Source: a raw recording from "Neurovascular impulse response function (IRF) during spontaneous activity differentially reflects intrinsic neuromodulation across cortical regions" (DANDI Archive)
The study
The authors image the dorsal cortex of awake, head-fixed mice during spontaneous activity, to test whether the coupling between neuronal activity and haemodynamics depends on neuromodulation. Some mice were recorded before and after noradrenergic receptor blockade.

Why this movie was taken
It is one of many recordings, not chosen for what it shows, and may be uneventful. It shows male Thy1-jRGECO1a mouse Thy1_307 (implanted cannula), 70-80 min after injection of the blockers. One hemisphere is seen through a cranial window, anterior up. Left: population neuronal calcium (jRGECO1a). Right: total haemoglobin, i.e. blood volume, from reflectance; dilating vessels brighten. Both show the same field as change from each pixel's clip median; brighter is more. Single cells are not resolved. The clip covers 54 s in 181 frames, 0.3 s apart; every second haemoglobin frame is interpolated. There is no stimulus. Pupil diameter is about 2-6% of eye diameter before 30 s and 6-11% after; the largest whisking and body-movement values fall at 46-48 s. Calcium is corrected for haemoglobin absorption, but vessel artefacts can remain; motion and bleaching are uncorrected. Spatial scale is not recorded.

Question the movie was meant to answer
Under noradrenergic blockade, how do spontaneous calcium and blood volume vary across the cortex and over time, and how are they related to each other and to arousal?

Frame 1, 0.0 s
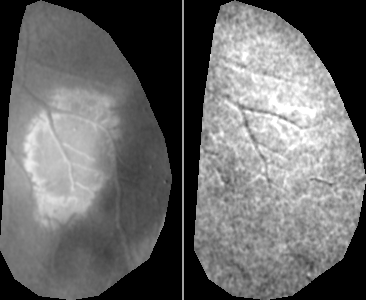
Cortical pyramidal neurons expressing jRGECO1a report pooled population calcium across one dorsal hemisphere, while haemoglobin reports the volume of blood in the pial vessels and the capillary bed beneath. Normally, active neurons, interneurons and astrocytes dilate nearby arterioles, so blood volume follows activity by about a second or more. Noradrenaline from the locus coeruleus rises with arousal, modulates cortical neurons and can constrict vessels directly. Receptor blockade therefore tests how much of the activity-blood coupling, and of its link to arousal, depends on that signal.

The pupil is small, but blocking alpha-1 receptors on the iris dilator narrows the pupil by itself (in patients, PMC11451146), so pupil size is a poor guide to arousal here if the blockers include one. Calcium is about 12% above its clip median in a large central territory and near its median laterally and posteriorly: a burst is already under way, so its start is unseen. The ragged bright rim and brighter vessel branches inside the territory are odd for ordinary activity. Saturation or imperfect haemoglobin correction could give that shape, and a spreading depolarization cannot be excluded from one frame.

Blood volume is already high over central and anterior cortex and less so posteriorly. A large branching surface vessel looks dark, more probably a vein outlined by slight brain motion than a constricting artery.

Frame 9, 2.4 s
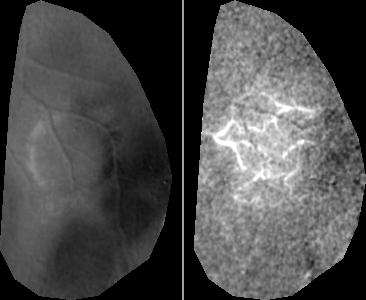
The central cortex is ending a burst of population activity while its surface arteries are dilated. Calcium peaks near 0.3 s, falls from about 13% to 3% by 1.5 s and leaves a faint medial edge; lateral and posterior cortex sit below their medians. This quick decline argues against spreading depolarization, which typically lasts tens of seconds. The interior falls faster than the rim, from 12-13% to 6% by 1.2 s while the medial rim barely drops. A detector pinned at a ceiling would hold the interior flat, so fixed saturation does not explain the pattern; partial saturation, imperfect absorption correction or a real difference between interior and rim could.

Blood volume over the territory is already more than 1 µM above its median when the clip opens, and a network of fine branches sharpens from about 0.3 s and is still strong at 2.4 s, most clearly in a medial trunk. These are probably pial arterioles relaxing in response to local signals from active neurons. Because the burst began before the clip, their delay cannot be measured here. Whisking is slightly raised over these two seconds, so the burst may go with a small movement.

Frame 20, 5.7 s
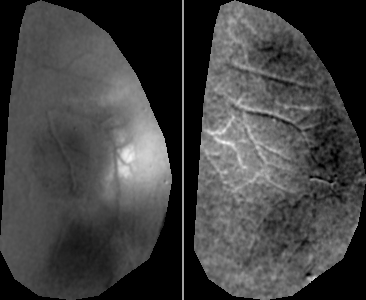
Activity moves out of the central cortex into lateral cortex in separate flashes, while the arteries from the first burst return toward resting calibre. The anterolateral border of the central territory lights up briefly at 2.7 s and again at 3.6 s, when a small medial remnant is fading. Most of the hemisphere goes quiet at 3.9 s. Calcium then rises in lateral cortex at 4.2-4.8 s, drops back by 5.4 s and flares more strongly near the lateral margin at 5.7 s, with the centre now slightly below its median. Because silence separates these steps, neighbouring areas recruited in sequence by thalamic or long-range input fit better than one continuous travelling wave. Posterior cortex also flares weakly and briefly, so activity is not one uniform cortical state.

The medial arterial tree stays dilated until about 3.6 s, then narrows over some 2 s, outlasting its calcium burst by several seconds, as slow vascular relaxation would predict. Lateral blood volume falls steadily to about 1.3 µM below its median by 5.1-5.4 s, after several quiet seconds there; if coupling holds, it should rise within a second or two of the new activity. Paired dark and bright edges on the large vessels fit brain motion, not calibre change.

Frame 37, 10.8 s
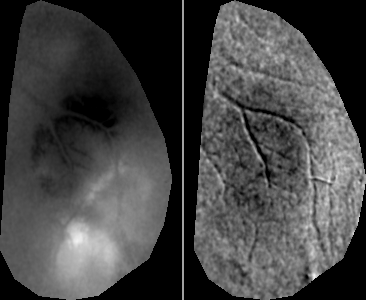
Lateral cortex now gains blood after its calcium burst, as expected if coupling persists, while the central territory loses blood and posterior cortex takes over the activity. Lateral calcium stays high and peaks at 6.9 s, drops by 7.5 s and partly returns at 8.1-8.4 s. Lateral blood volume, about 1.2 µM below its median at 5.7 s, reaches the median by about 8 s and exceeds it by 9.6-9.9 s, a lag of a few seconds. The gain is diffuse, so it probably reflects capillaries and small arterioles more than the large surface vessels.

Central cortex stays mostly quiet and its blood volume falls below the median from about 7.5 s, lowest at 9.0 s, its arteries having narrowed: either an undershoot or simply low local drive. Posterior cortex, probably visual areas, alternates between dim and active over a second or so. A posterolateral focus appears at 9.3 s and persists to 10.2 s, then posterior cortex fires, peaking at 10.5 s and still strong at 10.8 s. These swings resemble the slow up- and down-states of a resting or drowsy cortex. Posterior blood volume climbs from low to about its median between 9.0 and 10.5 s, probably in response to the earlier flickers, since most of the rise comes before the strong burst.

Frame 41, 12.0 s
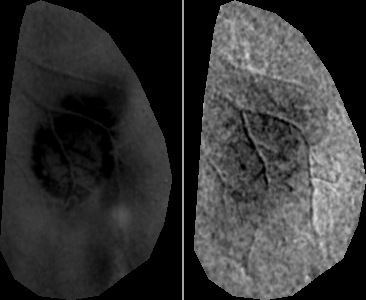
A brief wave of population activity crosses most of the hemisphere, and then the neurons fall quiet almost together. Calcium, already high posteriorly, rises in lateral cortex at 11.1 s and peaks there at 11.4 s as anterior cortex joins in. Lateral calcium fades first, and by 12.0 s nearly every region is below its median, except a small posterolateral focus. An up-state ending in a synchronous down-state fits a resting or drowsy cortex; the cells probably lost recurrent or thalamic drive together. Mice that go 10-15 s without moving are often asleep (PMC7758068), but state was not measured independently here and the blockers may themselves narrow the pupil. Surface vessels look dark during the surge and bright during the silence, probably because they mask the tissue swing, which argues against a simple flicker in illumination.

The central cortex hardly joins, apart from its anterolateral and lateral borders, so the wave is not truly global, and its blood volume stays low. Posterior and lateral blood volume barely changes across this second: the lateral excess predates the surge, and the posterior burst at 10.5-10.8 s has not yet added to its supply. Any response to this surge should still be developing.

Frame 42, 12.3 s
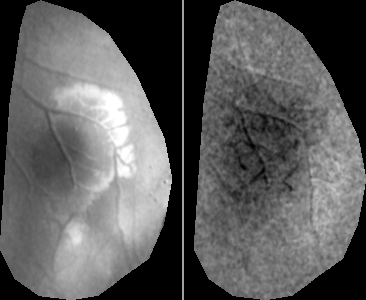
Cortical neurons leave the down-state abruptly: within one 0.3 s frame, calcium climbs from low nearly everywhere to high across anterior, lateral and posterior cortex. The strongest rise is along the anterolateral border of the central territory, which was among the most depressed areas at 12.0 s, and a second patch is active posteriorly, probably in visual areas. Medial-central cortex lags. Recurrent excitation or a thalamic volley probably restarts the network; after such a short silence, many cells may be ready to fire together. At this sampling, I cannot tell which region leads.

The large surface vessels again look dark against the active tissue, supporting masking. Inside the central territory calcium reaches only about 2%, far below the 13% it showed at 0.3 s, so no signal ceiling is holding it down: that tissue has probably not yet been recruited.

Blood volume has not followed: the central territory is about 0.9 µM below its median and its fine arterial branches stand out dark, so they remain narrow, which is unsurprising after 0.3 s. If coupling persists, they should dilate within a second or two.

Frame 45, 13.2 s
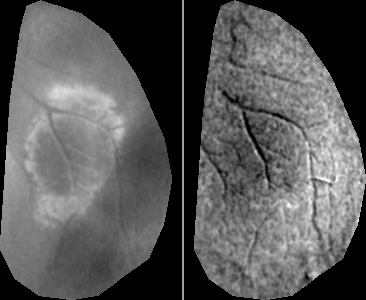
The up-state sweeps from lateral to medial cortex and then shuts down in much the same order. Lateral calcium is already fading at 12.6 s, while a posterior focus peaks and the medial and posterior borders of the central territory light up; the territory and the tissue near the midline peak at 12.9 s, the territory at about 9%. By 13.2 s lateral and posterior cortex are back near or below their medians, whereas the central border is fading but still active. Lateral areas therefore lead medial ones by about 0.3-0.6 s. Local excitatory spread or staggered thalamic drive could both produce it, and the central territory now clearly takes part. Whisking, averaged over 12-14 s, is about twice its usual level, so a small movement may accompany this burst, though which came first is unresolved.

Central arterioles begin to relax: their fine dark branches largely disappear between 12.6 and 13.2 s, and central blood volume climbs from 0.9 to about 0.4 µM below its median, within a second of the calcium rise. The large vessels' sudden paired dark and bright edges indicate brain motion, but the gain is also present in the tissue between vessels.

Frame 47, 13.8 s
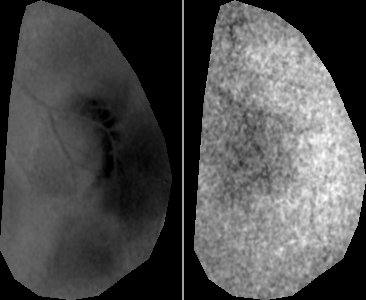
The cortical network finishes dropping into a down-state, with lateral neurons quieting first and medial ones last. At 13.5 s, calcium is already lowest laterally while the anterior and medial borders of the central territory keep a faint trace of activity. By 13.8 s that trace is gone, nearly the whole hemisphere is dim, and the lateral border of the central territory is lowest of all. Loss of recurrent excitation probably follows the same lateral-to-medial path as the up-state. Imperfect absorption correction could deepen the lateral low.

The whole hemisphere, meanwhile, gains blood about 1.5 s after the 12.3 s surge. Lateral tissue is fullest, about 1.5 µM above its median, and anterior, posterior and posterolateral tissue rises too. The earlier 11.4 s peak probably contributes. Blood is therefore high where neurons are now quietest, as a delayed supply response would produce. Central tissue still looks emptier than its surroundings, but it has gained as much as they have: it climbs by about 1 µM, from well below its median to the median, and its fine dark branches have gone. The central burst was therefore supplied from a low starting level.

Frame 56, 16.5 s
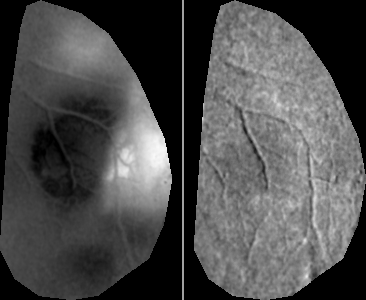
Activity restarts from a local posterior focus this time, while lateral cortex stays silent for about two more seconds. At 14.7 s calcium rises in a strip along the posterolateral border of the central territory; it then moves posteromedially, and a compact focus, probably in higher visual areas, persists from 15.0 to 16.2 s. Lateral neurons recover abruptly, modestly at 16.2 s and strongly at 16.5 s, with anterior cortex joining as the posterior focus shuts off. Thalamic or long-range input could recruit these areas together. The lateral lead I described at 13.2 s is therefore not a fixed rule.

Central calcium falls as lateral calcium rises, perhaps through inhibition, or simply because central cortex enters its own down-state.

Lateral blood stays high until about 15.0 s and is near its median by 15.6-16.5 s, consistent with delayed relaxation after the silence. The new burst has no visible vascular response yet, and posterior tissue shows no clear gain despite over a second of activity, so coupling there looks weak or slow. Paired vessel edges again indicate motion.

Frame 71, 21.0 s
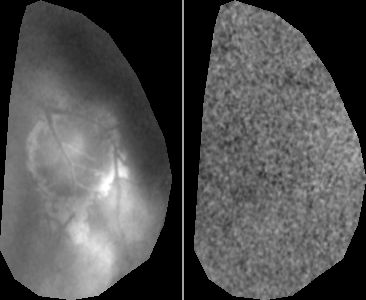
Cortical activity breaks into short, regional up-states, then restarts from the back of the hemisphere. Lateral neurons quiet by 17.4 s as the posterior cortex becomes active in an arc, then recover by 18.0 s together with the anterolateral border of the central territory. By 19.5 s that border is silent while the medial interior is modestly active, so neighbouring areas alternate. A deep down-state follows at 20.4 s, sparing only a posterolateral focus. At 21.0 s posterior cortex and the central territory fire, most strongly at the latter's posterolateral border, while anterior and far-lateral cortex stay quiet. The surviving focus may seed this restart through long-range or local excitation, although a thalamic volley could also recruit these areas.

Blood volume changes little: lateral tissue shows no clear gain after the strong 16.5 s burst, unlike after 12.3 s, and central tissue stays slightly low. Perhaps that burst was too brief, or coupling here varies between events; noise could hide a small response. The vessel edges that come and go still look like motion. Any dilation after the 21.0 s surge is yet to come.

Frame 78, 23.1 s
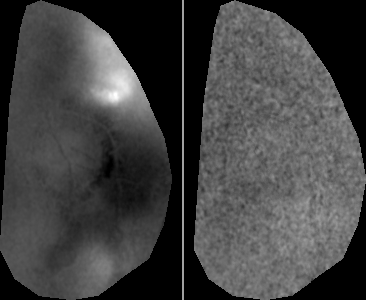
The up-state does not spread into a hemisphere-wide wave. It breaks into local pockets, then reappears in anterolateral cortex while lateral cortex falls silent. Central and posterior neurons stay active to 21.3 s, then calcium collapses by 21.6 s, leaving a posterolateral focus that shifts farther laterally by 22.2-22.5 s. The medial interior of the central territory stays modestly active as its lateral border drops deeply. Anterolateral cortex, probably orofacial sensory or lateral motor areas, rises faintly at 21.6-21.9 s and again at 22.5 s, fires strongly by 22.8 s and persists at 23.1 s. Because the tissue between stays quiet, long-range or thalamic input is likelier than continuous local spread, and separate local generation is also possible.

Blood volume starts to climb over most of the hemisphere by 23.1 s, by 0.1-0.3 µM, about two seconds after the posterior and central burst. The gain is largest centrally, where blood has been below its median and is still slightly low, and small against the noise. A rise this widespread cannot be assigned to one burst, so it says little about posterior coupling in particular. No central arterial dilation is clear; the vessel edges at 22.2-22.5 s fit motion. Any anterolateral response is still due.

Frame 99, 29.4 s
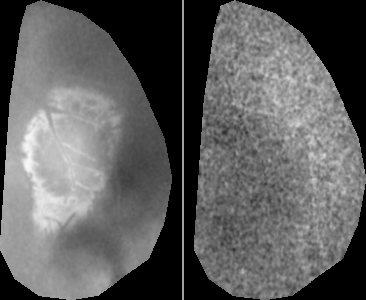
Lateral cortex gets a clear delayed blood supply, just as activity switches to the central and medial cortex. The anterolateral burst gives way to lateral cortex and the anterolateral border of the central territory by 24.0 s; most of the hemisphere drops into a brief down-state at 24.6 s, sparing a posterolateral patch, and lateral cortex and that border fire again at 24.9 s. The activity breaks into weaker lateral and posterolateral patches by 26.4-27.3 s. Local spread now looks more plausible than it did at 23.1 s, although staggered thalamic drive also fits.

Blood volume starts rising anterolaterally at 23.1-23.4 s, within a second of the burst there, and reaches about 0.6 µM above its median by 24.6 s. It peaks at 27.0-27.3 s as a band along the route the activity took, probably summing several bursts. It fades slowly as those neurons quiet, so coupling persists here under blockade; the vessel edges at 24.0-25.2 s are motion.

After an even lull at 28.2 s, the central territory begins firing at 28.8 s and is strong by 29.4 s, with medial cortex raised and lateral cortex quiet. It repeats the opening burst's shape. Whisking roughly doubles over 28-30 s while the pupil is still small, so this burst goes with a small movement. Central blood is near its median; its arterioles should dilate within about two seconds.

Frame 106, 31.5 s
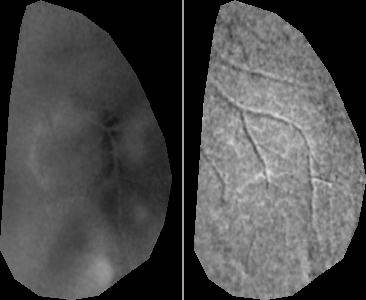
The central cortex ends its burst from lateral to medial, and its blood supply rises as the neurons fall quiet. Calcium stays high to 30.0 s, though its anterolateral part is already fading. It has collapsed by 30.6 s, leaving a medial rim that fades by 31.5 s while the lateral border drops deepest. Local recurrent drive probably fails first on the lateral side. A posterior focus strengthens from 30.9 s, and faint lateral patches reappear by 31.2-31.5 s, so activity is again shifting between regions.

Central blood volume climbs from about its median at 29.4 s to 0.6-0.8 µM above it by 30.6-31.2 s, and fine branches in the posterior part of the territory brighten from 30.9 s. They persist at 31.2 s, when motion edges are weak, so they are probably arterioles dilating about 2 s after the burst began, as predicted. Anterolateral blood meanwhile fades toward its median. Coupling thus survives blockade here. The pupil enlarges only after the burst has started and whisking has risen, so the order fits a small arousal or movement event that includes the burst better than a later arousal shift ending it, though two-second averages cannot settle this.

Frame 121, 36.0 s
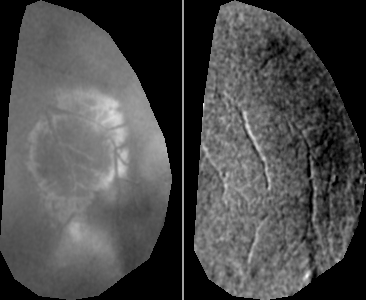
The central territory completes its blood response to the last burst, then fires again, more weakly, as that supply subsides. Its fine branches stay brighter than the tissue between them through 32.4-34.8 s, whichever way the large-vessel motion edges point, confirming arteriolar dilation. Blood is highest around 33.6-34.2 s, about five seconds after that burst began, and is back near its median by 36.0 s.

Neurons meanwhile pass through a broad down-state at 32.4 s. Lateral cortex flickers weakly at 33.0 s, then a posterolateral patch and a compact posterior focus, probably visual cortex, at 33.6 s; the focus persists as lateral activity dies by 35.4 s. The central territory, silent at 35.4 s, fires by 36.0 s, but reaches only about 5%, less than half its level at 29.4 s, so its interior is far from any signal ceiling. Recovery during silence may prime it for recurrent or thalamic input.

Lateral blood falls to about 1.2 µM below its median by 36.0 s. Lateral calcium is at or below its own median for nearly all of 28.5-35.4 s, so low local drive is enough to explain this, and no failure of coupling need be invoked; an undershoot or constriction could add to it. Any central dilation after this smaller burst is still due.

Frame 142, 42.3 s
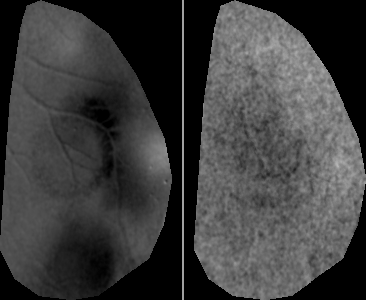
Activity passes from the central territory to lateral cortex, and lateral blood volume finally rises. The central burst has collapsed by 37.2 s, with lateral neurons quietest. Lateral and posterolateral cortex fires by 38.1 s and anterolateral cortex by 39.3 s, followed by a train of strong lateral bursts from 39.6 s to 41.4 s; the last and largest reaches the posterolateral border of the central territory. Recurrent spread or staggered thalamic input could link these bursts. By 42.3 s most neurons are silent, deepest at the anterolateral central border and in posterior cortex, with activity left only near the lateral margin.

Lateral blood stays about 0.9 µM low to 40.2 s, then climbs quickly, passing its median at 41.4 s and exceeding it by 42.3 s, as does anterior blood. The climb starts about 1 s after the strong train begins and 2-3 s after the first, weaker burst, so summed drive from several bursts probably dilated the small vessels.

The central dilation I predicted is barely there: central blood gains at most about 0.3 µM by 37.5-37.8 s and is low again by 38.4 s. The preceding burst was short and less than half as strong as the one at 29.4 s, so a small response is what graded coupling would give.

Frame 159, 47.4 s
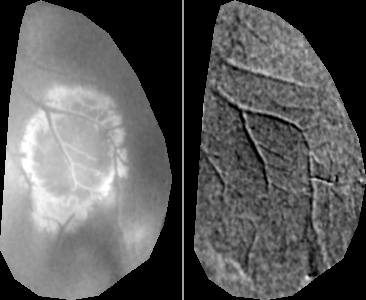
Activity breaks into brief local up-states, then the central territory fires its broadest and strongest burst so far as the mouse moves most. Neurons in its posterior part are modestly active at 43.2 s. Lateral cortex and patches along the territory's lateral border follow at 44.1 s, then a posterolateral focus at 44.7 s. At 46.5 s the anterolateral border is deeply silent. Posterior cortex and the posterolateral border fire first, at 46.8 s; the rest of the territory joins at 47.1 s and is strongly active by 47.4 s, with medial cortex raised. The posterior lead repeats the order seen before the 21.0 s burst and suggests local spread or a thalamic volley entering there.

The largest whisking and body-movement values span this burst, so sensory feedback, motor-related thalamic input or cholinergic input may have widened it despite the blockade. Whisking was also above its usual level around the central bursts at 0, 12.9, 28.8 and 36.0 s, though not at 21.0 s, so most central bursts go with movement; two-second averages cannot say which comes first.

Lateral and anterior blood volume stays raised through 45.0-45.6 s, consistent with repeated lateral drive. Central blood remains low; the sharp vessel edges at 47.4 s fit movement, not dilation. A response to this burst is still due.

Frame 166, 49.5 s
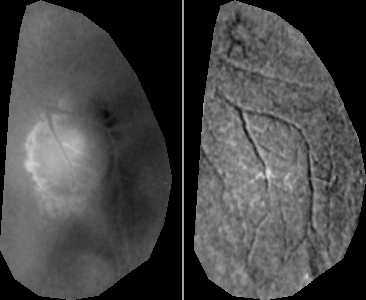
Movement-period activity in the central territory outlasts the earlier bursts, and its blood supply now follows. Calcium peaks at 48.0 s, when posterolateral cortex is also strongly active, then fails from lateral to medial. By 49.5 s the medial rim and interior are still active, while the anterolateral border is deeply silent. Motor-related thalamic or cholinergic input may have prolonged the up-state, with recurrent drive again failing laterally first. The interior's jump at 48.0 s does not fit a fixed saturation ceiling, so saturation is probably partial or combined with imperfect absorption correction.

Central blood volume, low at 47.4 s, rises above lateral levels by 48.9 s, and fine branches around the distal end of the medial vessel brighten by 49.5 s. This is probably arteriolar dilation, 1.5-2 s after onset: coupling survives blockade during movement too. Lateral blood falls as its neurons quiet. An anterior vessel tree stays dark from 48.6 s even when motion edges weaken; it may be constricting, though a lasting small brain shift is possible.

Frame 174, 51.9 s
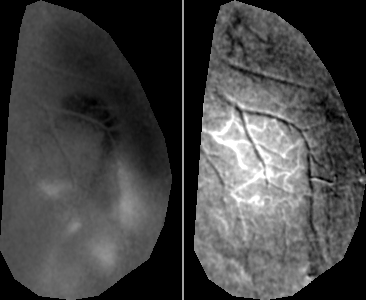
The central territory now receives the largest rise in blood of the clip, after its longest, movement-period burst. Fine branches brighten across the whole territory by 50.4 s, a medial trunk joins them by 50.7 s, and tissue between them brightens through 51.9 s. These are probably branching pial arterioles, with dilation conducted upstream along their endothelium and muscle; surrounding tissue probably gains capillary blood too. Central blood volume climbs by about 2.2 µM, from 0.8 below its median to 1.4 above, and levels off 4.5 s after the burst began; the level reached is similar to that at 3 s, but the climb is the biggest. It matches the territory's outline, so local coupling remains strong under blockade. The burst's size and length, movement or both may explain it.

Central calcium, falling since 48.6 s, is almost gone by 51.3-51.6 s, before blood peaks. Activity fragments: posterolateral patches at 50.4-50.7 s, a recurring compact posterior focus, a brief anterolateral flash at 51.6 s, then a lateral strip at 51.9 s as the anterolateral border falls silent.

Lateral and anterior blood is low, and the anterior tree stays dark even at 50.4 s, when most motion edges weaken. That favours constriction, probably through non-adrenergic signals, although low local drive or a lasting brain shift remains possible.

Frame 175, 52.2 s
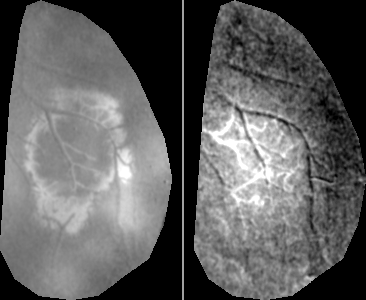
The central territory and its surroundings jump from a down-state into a strong up-state within one 0.3 s frame. The anterolateral border, deepest in silence at 51.9 s, fires strongly, along with the medial and posterior borders. The peak lies just beyond the lateral border, next to the lateral strip that was already active. That strip may have seeded the burst through local excitation, but a thalamic volley recruiting a rested network fits equally well. Anterior and far-lateral calcium also rises modestly. The largest body movement ended several seconds earlier, but whisking averaged over 52-54 s is again about twice its usual level, so this burst too may go with a small movement. The interior reaches only about 7% while the rim reaches 10-13%; since the interior rose to 18-19% at 48 s, it is not at a ceiling, and its weaker recruitment may be real.

Blood volume hardly changes, so imperfect absorption correction is unlikely to create the surge. The arterioles are still dilated from the 47.4 s burst: high blood and high calcium now coincide without this burst having caused the dilation. Its own response would need another second or two, and may simply prolong the current one. Anterior and lateral blood stays low.

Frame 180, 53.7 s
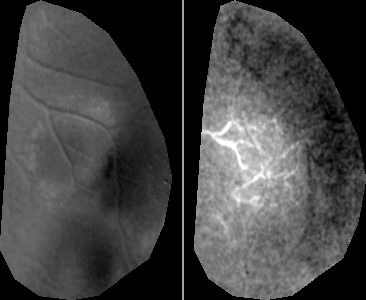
The burst spreads briefly into anterior and far-lateral cortex by 52.5 s, then the network drops into a down-state within about a second. Neurons at the lateral border and in a posterior patch, probably visual cortex, fail first (52.8-53.1 s), while a small focus near the posterior pole, the medial rim and the anterolateral border hold on longer. By 53.7 s only faint traces remain, and the lateral border is deepest. Recurrent drive probably collapses there first, but the anterolateral border's persistence shows that lateral-to-medial failure is not a strict rule.

Central arterioles stay dilated, the medial trunk most clearly, but central blood has begun to slip from its 51.6-52.5 s plateau, from about 1.4 to 1.1 µM above its median. This supply probably combines the 47.4 s response with any contribution from the new burst, which has not yet produced a second rise. Anterior and lateral blood is still falling. The anterior tree stays about 0.6 µM darker than the tissue around it through 53.4 s, as its surroundings darken too, so constriction there remains possible, as does a lasting brain shift.

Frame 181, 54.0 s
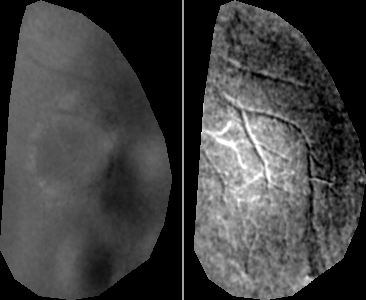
Far-lateral neurons begin a local up-state while the adjoining lateral border stays silent, so the down-state is already giving way unevenly. Calcium rises near the lateral margin within 0.3 s; a faint posterior strip recovers as the silent patch beside it narrows, and the central territory stays near its median with a weak rim. Thalamic input or local recurrent drive could restart these areas. None is likely to owe this activity to blood arriving now, since lateral blood is still low.

The central arterial trunk remains dilated and the surrounding tissue full of blood, a supply outlasting its burst, but it is now receding: branches and tissue between them have both lost about a third of their excess since 51.6 s, so the weaker look of the fine branches is partly real narrowing. No second peak has followed the 52.2 s burst yet. Vessel outlines vanish from calcium as they reappear in haemoglobin because the 53.7 s haemoglobin frame averages two frames with opposite motion edges: its clean look does not mean a still brain, and some vessel "masking" in calcium may be correction mismatch.

Central coupling clearly survives blockade, but this clip alone cannot show how blockade changed it.

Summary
In active cortex, neurons and neighbouring cells signal arterioles to dilate, so blood volume normally follows calcium after a delay. Here, pyramidal populations alternated between regional up-states and down-states. The central territory fired around 0, 12.9, 21.0, 28.8-30.3, 36.0, 47.1-50 and 52.2 s. Between these bursts, activity moved among lateral, anterolateral and posterior cortex, with near-hemispheric surges at 11.4 and 12.3 s and broad silence at 12.0, 13.8 and 24.6 s. Central bursts often, but not always, failed from lateral to medial.

Blood volume changed more slowly. Central blood began rising within 1-2 s of the bursts at 12.9, 28.8 and 47.1 s and peaked 1.5-6 s after onset; lateral tissue gained blood diffusely around 8-10, 13.8, 27.3 and 42.3 s. Central blood was low at 12.3 s and climbed most, by about 2.2 µM, to a peak at 51.6-52.5 s, when lateral and anterior blood was low. Local vasodilator signals, probably with conducted dilation along arteries, would explain this delayed, regional supply.

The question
The movie answers partly. Under blockade, calcium and blood volume both vary by region, and blood follows calcium in every region measured, with the best match 2-4 s later, strongest centrally (3.6 s, r about 0.65; see 47.1-51.9 s). Responses look graded: the weak 36.0 s burst (5%) drew almost no blood, the 47.1 s burst (17%) the most. The response to the 16.5 s lateral burst was unclear. Central activity also follows behaviour: whisking is raised around every central burst except 21.0 s (r about 0.6 with central calcium, none with lateral), and the largest movement goes with the largest burst. Spontaneous fidgets are known to drive such signals (PMC8802326). Two-second averages leave cause and order open, and pupil size may be narrowed by the blockers themselves (PMC11451146). In this mouse's pre-injection clip the best central lag is about 0.6 s, but it was also moving far more and had a wide pupil, so blockade cannot be separated from state without vehicle recordings.

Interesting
1. The central territory repeatedly fires within nearly the same ragged border (0.0, 47.4 s). A fixed detector ceiling is excluded, since its interior reads 6-7% in some bursts and 19% in another. The border also appears 40-50 min after injection in this mouse but not before injection, when the interior responded most. Partial saturation, correction error or a changed pattern of recruitment could explain it. Recurrence is certain, its cause is not. Raw fluorescence counts, lower exposure and area mapping would test this.

2. Central bursts recruit blood unequally: clear rises follow 12.9, 28.8 and 47.1 s, but not 36.0 s. Burst size and duration explain the order of 36.0, 28.8 and 47.1 s, but the 12.9 s burst gained about 1 µM, more than the larger 28.8 s burst, perhaps because it started from low blood volume. I am moderately confident of this. Optogenetic bursts of graded duration at different baseline tones, with and without cholinergic blockers, would test it.

3. Lateral and anterior blood falls while central blood rises (50-54 s), and an anterior vessel tree stays dark from the movement onward. This could be low local drive, constriction or diversion of flow between territories. The opposition is clear, active constriction uncertain. Two-photon measurements of arteriole diameter and red-cell speed in both regions, corrected for motion, would separate these.

